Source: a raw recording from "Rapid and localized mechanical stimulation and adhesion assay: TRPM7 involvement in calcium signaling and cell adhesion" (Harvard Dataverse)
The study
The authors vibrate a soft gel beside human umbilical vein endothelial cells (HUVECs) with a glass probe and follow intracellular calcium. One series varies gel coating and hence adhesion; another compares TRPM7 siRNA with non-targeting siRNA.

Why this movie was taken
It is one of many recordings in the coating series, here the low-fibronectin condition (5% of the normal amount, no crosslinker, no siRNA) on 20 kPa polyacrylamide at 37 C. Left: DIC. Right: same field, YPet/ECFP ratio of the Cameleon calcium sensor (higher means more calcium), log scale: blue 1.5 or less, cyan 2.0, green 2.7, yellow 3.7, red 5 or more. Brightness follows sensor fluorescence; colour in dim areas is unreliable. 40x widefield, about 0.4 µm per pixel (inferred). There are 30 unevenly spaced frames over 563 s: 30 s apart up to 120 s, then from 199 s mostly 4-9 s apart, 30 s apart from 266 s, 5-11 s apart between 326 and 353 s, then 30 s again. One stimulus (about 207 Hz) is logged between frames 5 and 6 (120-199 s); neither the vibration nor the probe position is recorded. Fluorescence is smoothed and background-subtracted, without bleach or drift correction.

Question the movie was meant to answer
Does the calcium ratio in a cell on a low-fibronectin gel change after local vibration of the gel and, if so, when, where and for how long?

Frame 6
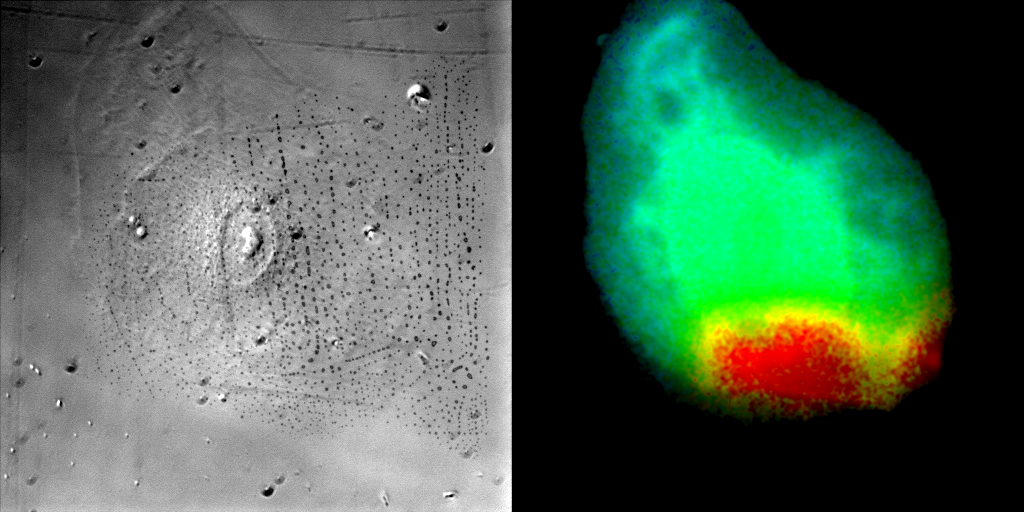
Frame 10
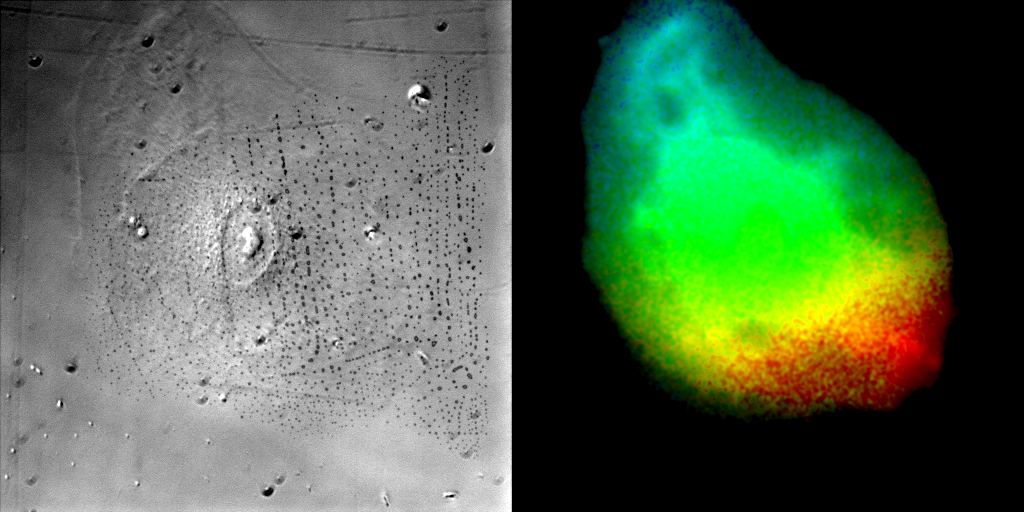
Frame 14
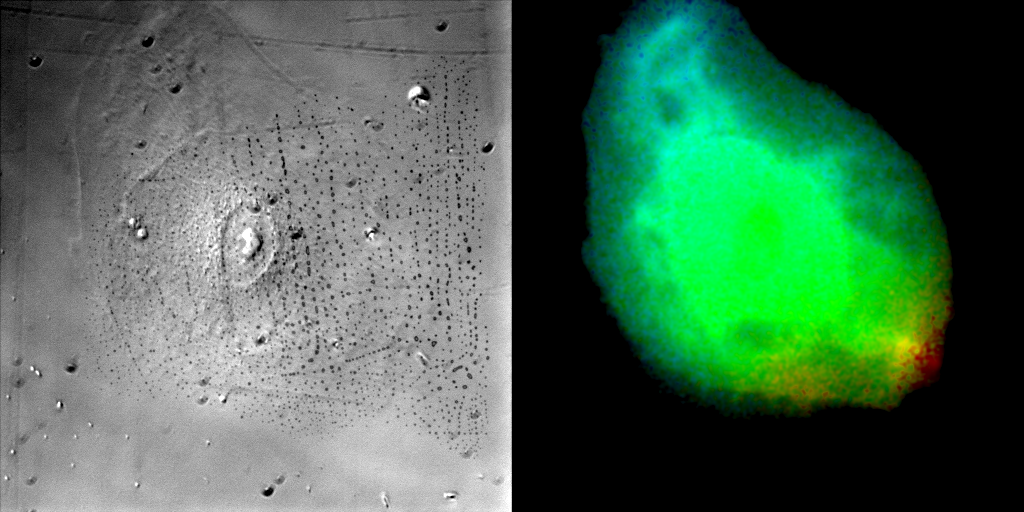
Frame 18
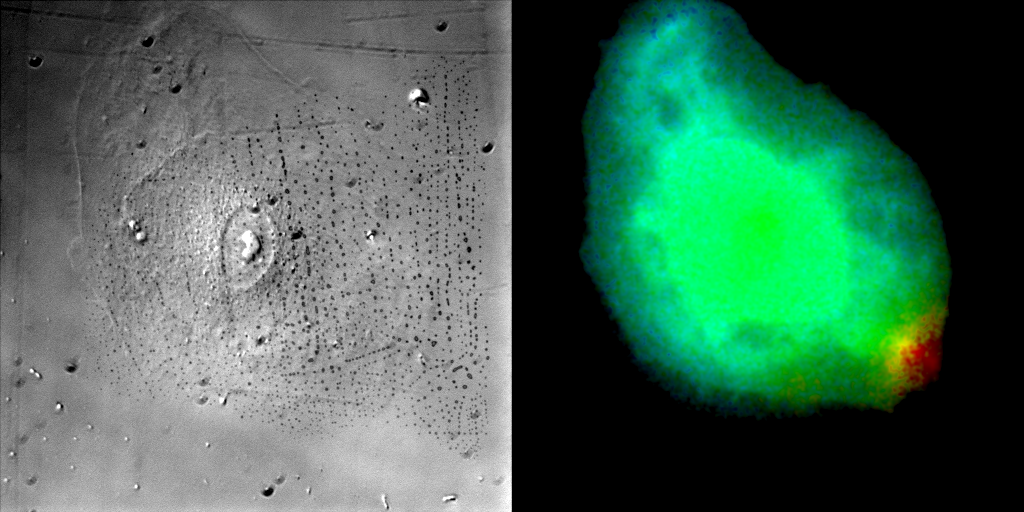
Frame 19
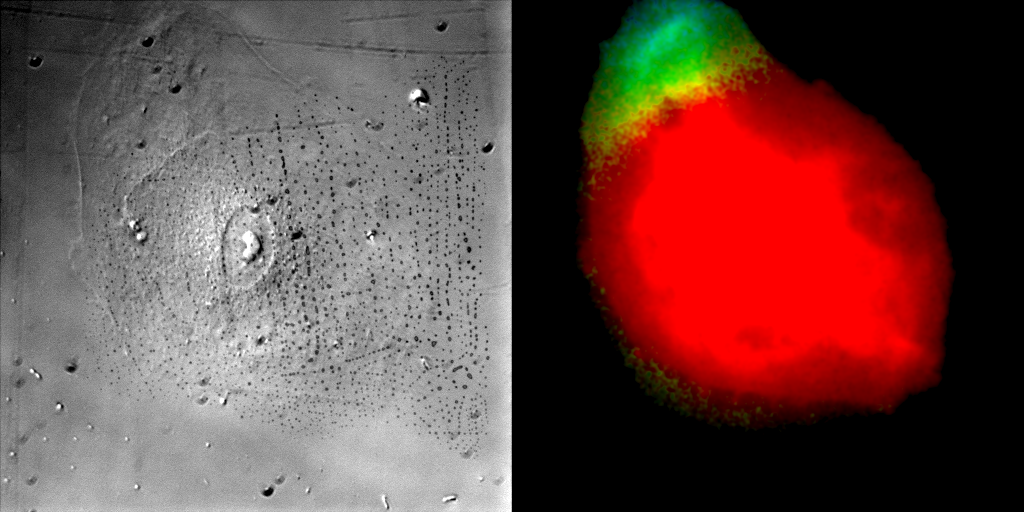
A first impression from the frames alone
A large calcium rise fails to ignite the cell, then a much smaller one at the same corner is followed by a nearly cell-wide wave. Seen: in frames 6-9 the ratio reaches 5 or more along the whole lower margin and right corner, yet it fades before the nucleus and never becomes a wave. In frame 18 only a compact corner focus is at 5 or more, and by frame 19 nearly the whole cell is. A simple fixed threshold predicts the reverse. Established: IP3 receptors need both IP3 and calcium, and reticulum load sets their excitability. Inference: excitability probably rose during the roughly 100 s between responses, through slow IP3 build-up or reticulum loading with calcium from the first rise. The first rise would then prime the cell rather than simply exhaust it. Alternatives are a separate, stronger trigger in the unsampled 30 s step, a wave source other than the corner, or high calcium inhibiting IP3 receptors during the first rise.

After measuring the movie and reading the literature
Large contained calcium rise, then delayed whole-cell wave
In 1 of 6 recordings examined, an endothelial cell beside a vibrated gel showed a large calcium rise that stayed at its lower edge and faded, then about 100 s later a small rise regrew at one corner of that area and, within the next 30 s, nearly the whole cell was high in calcium; why is untested.

What the claim needs and lacks comes first. Whether a first calcium rise primes a later wave needs an IP3 or reticulum-calcium reading, a PLC or store block between responses, and fast frames at wave onset; none exists here. The available test, sister recordings, came out against generality: 0 of 5 movies, and 0 of 3 that responded, show a delayed cell-wide wave.

The sequence itself is confirmed in this one cell of six. The first response, under way when imaging resumed at 199 s, covered 4924 um2 at ratio 4 or more by 209 s. It raised the nuclear region from 2.38 to only 2.99 and the upper half by at most 6%. Its front slowed and receded, as expected of local entry spreading by diffusion.

The right corner never regained its baseline of 2.1. It fell to about 3 and was back at 4.3 by 296 s, with a focus of 270 um2; regrowth at 266 s is equivocal. By the next frame, 30 s later, most of the cell was at the top of the scale, and 92% reached ratio 4 by 337 s.

Drift and frame errors cannot produce this, nor can widefield summing or smoothing. Sampling and clipping do limit it: peak heights cannot be compared, and the focus at 296 s may be the wave's own first moments, which would dissolve much of the size paradox. What remains is that the larger, near-saturated rise did not ignite this cell.

My best account is entry first, reticulum release later, near the corner, at about 50%. The nearest paper I opened, from the same laboratory, shows local and global responses in HUVECs as alternatives, the global ones needing PLC and stores. Stem-cell work gives about 20 s for influx and 100 s for release, under other conditions. Left as new is only the two in succession in one cell.

Several measurements go against it. The corner recovered early, but so, slightly, did the far end. Faint rises appeared outside the corner at 296 s. Weak late re-rises in two other cells stayed contained. Focal edge rises occur before stimulation, at unrelated sites, and at this cell's own tip, so a spontaneous focus that happened to spread is a serious rival.

The source paper scores only peak ratio near the probe and does not describe the delayed wave in its text; S5 Video could not be viewed.

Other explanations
Alternatives to a stimulus-linked late release at the corner (with it and the artefact line these sum to about 100%):
1. Independent spontaneous focal event that happened to spread (about 25%). For: edge foci before stimulation in C7, opposite the first site in NORMAL C4, and at this cell's tip at 443 s. Against: this focus lies in the still-raised corner. Light-evoked spiking is a weak sub-variant (near-UV, beta cells).
2. Unlogged second trigger or another wave source in the 296-326 s gap (about 12%). For: unsampled. Against: one stimulus logged, no DIC jump, corner rising before the gap.
3. Persistent leak from local damage at the corner, driving the wave (about 10%). For: long-lived raised corner. Against: later return to about 2.2, no lasting fluorescence loss, no obvious DIC lesion.
4. Imaging artefact (<3%). Against: checks.

Why excitability might differ between the two responses, given the best explanation; both untested:
a. Priming by the first rise through IP3 build-up or reticulum loading (about 20%). For: order and place. Against: 0 of 3 other responding cells showed a later wave, including two with clear contained rises; they were smaller first rises, so this narrows rather than refutes.
b. Calcium inhibition of IP3 receptors during the first rise, then recovery (about 15%). Established mechanism, no measurement here.
The remainder is unassigned, including no change of excitability at all.

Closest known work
Nearest: PMC3203865 (opened), same group, HUVEC, same kind of sensor, gel vibration. Same: local (20%) and global (80%) responses; global ones need influx, PLC and reticulum stores. Differs: alternative classes of cell, no local-then-delayed-global sequence in one cell in the passages read. Left as new: that sequence, in one cell, with a lingering corner focus between.
PMC4337650 (opened): laser-tweezer force on mesenchymal stem cells. Same: fast influx (about 20 s), slow reticulum release (about 100 s). Differs: cell type, release measured without external calcium, separate cell groups; bovine endothelial cells did not oscillate in that assay.
PMC4168753 (opened): osteoblast indentation. Same: local response to deformation, global to micro-injury, refractory periods. Differs: set by stimulus strength.
PMC4300085 (opened): model of abortive and propagating waves, citing oocyte work. Same: both kinds coexist. Differs: no mechanical stimulus.
PMC8346968 (opened): light-evoked spiking, a possible confounder; other cells and channels.
PMC7253181, PMC4288706 (not opened; search entries): puff-to-wave transition.

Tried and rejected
Drift, focus jump, duplicate frames and edge movement: none sufficient. Recovery order as proof of a corner source: rejected; only the first 40-80 px are clearly earlier, the middle is flat and the far end is also slightly early. Regrowth already at 266 s: equivocal. Comparing peak heights: impossible, ratio clipped at 5. Delayed waves in sister recordings: none in 5; weak late re-rises in two stayed contained. A search for pacemaker calcium build-up returned cardiac papers only; searches for delayed second responses found no match. Absence in these searches is weak evidence of absence in print. No call was left to rerun the truncated uncoated-cell numbers.

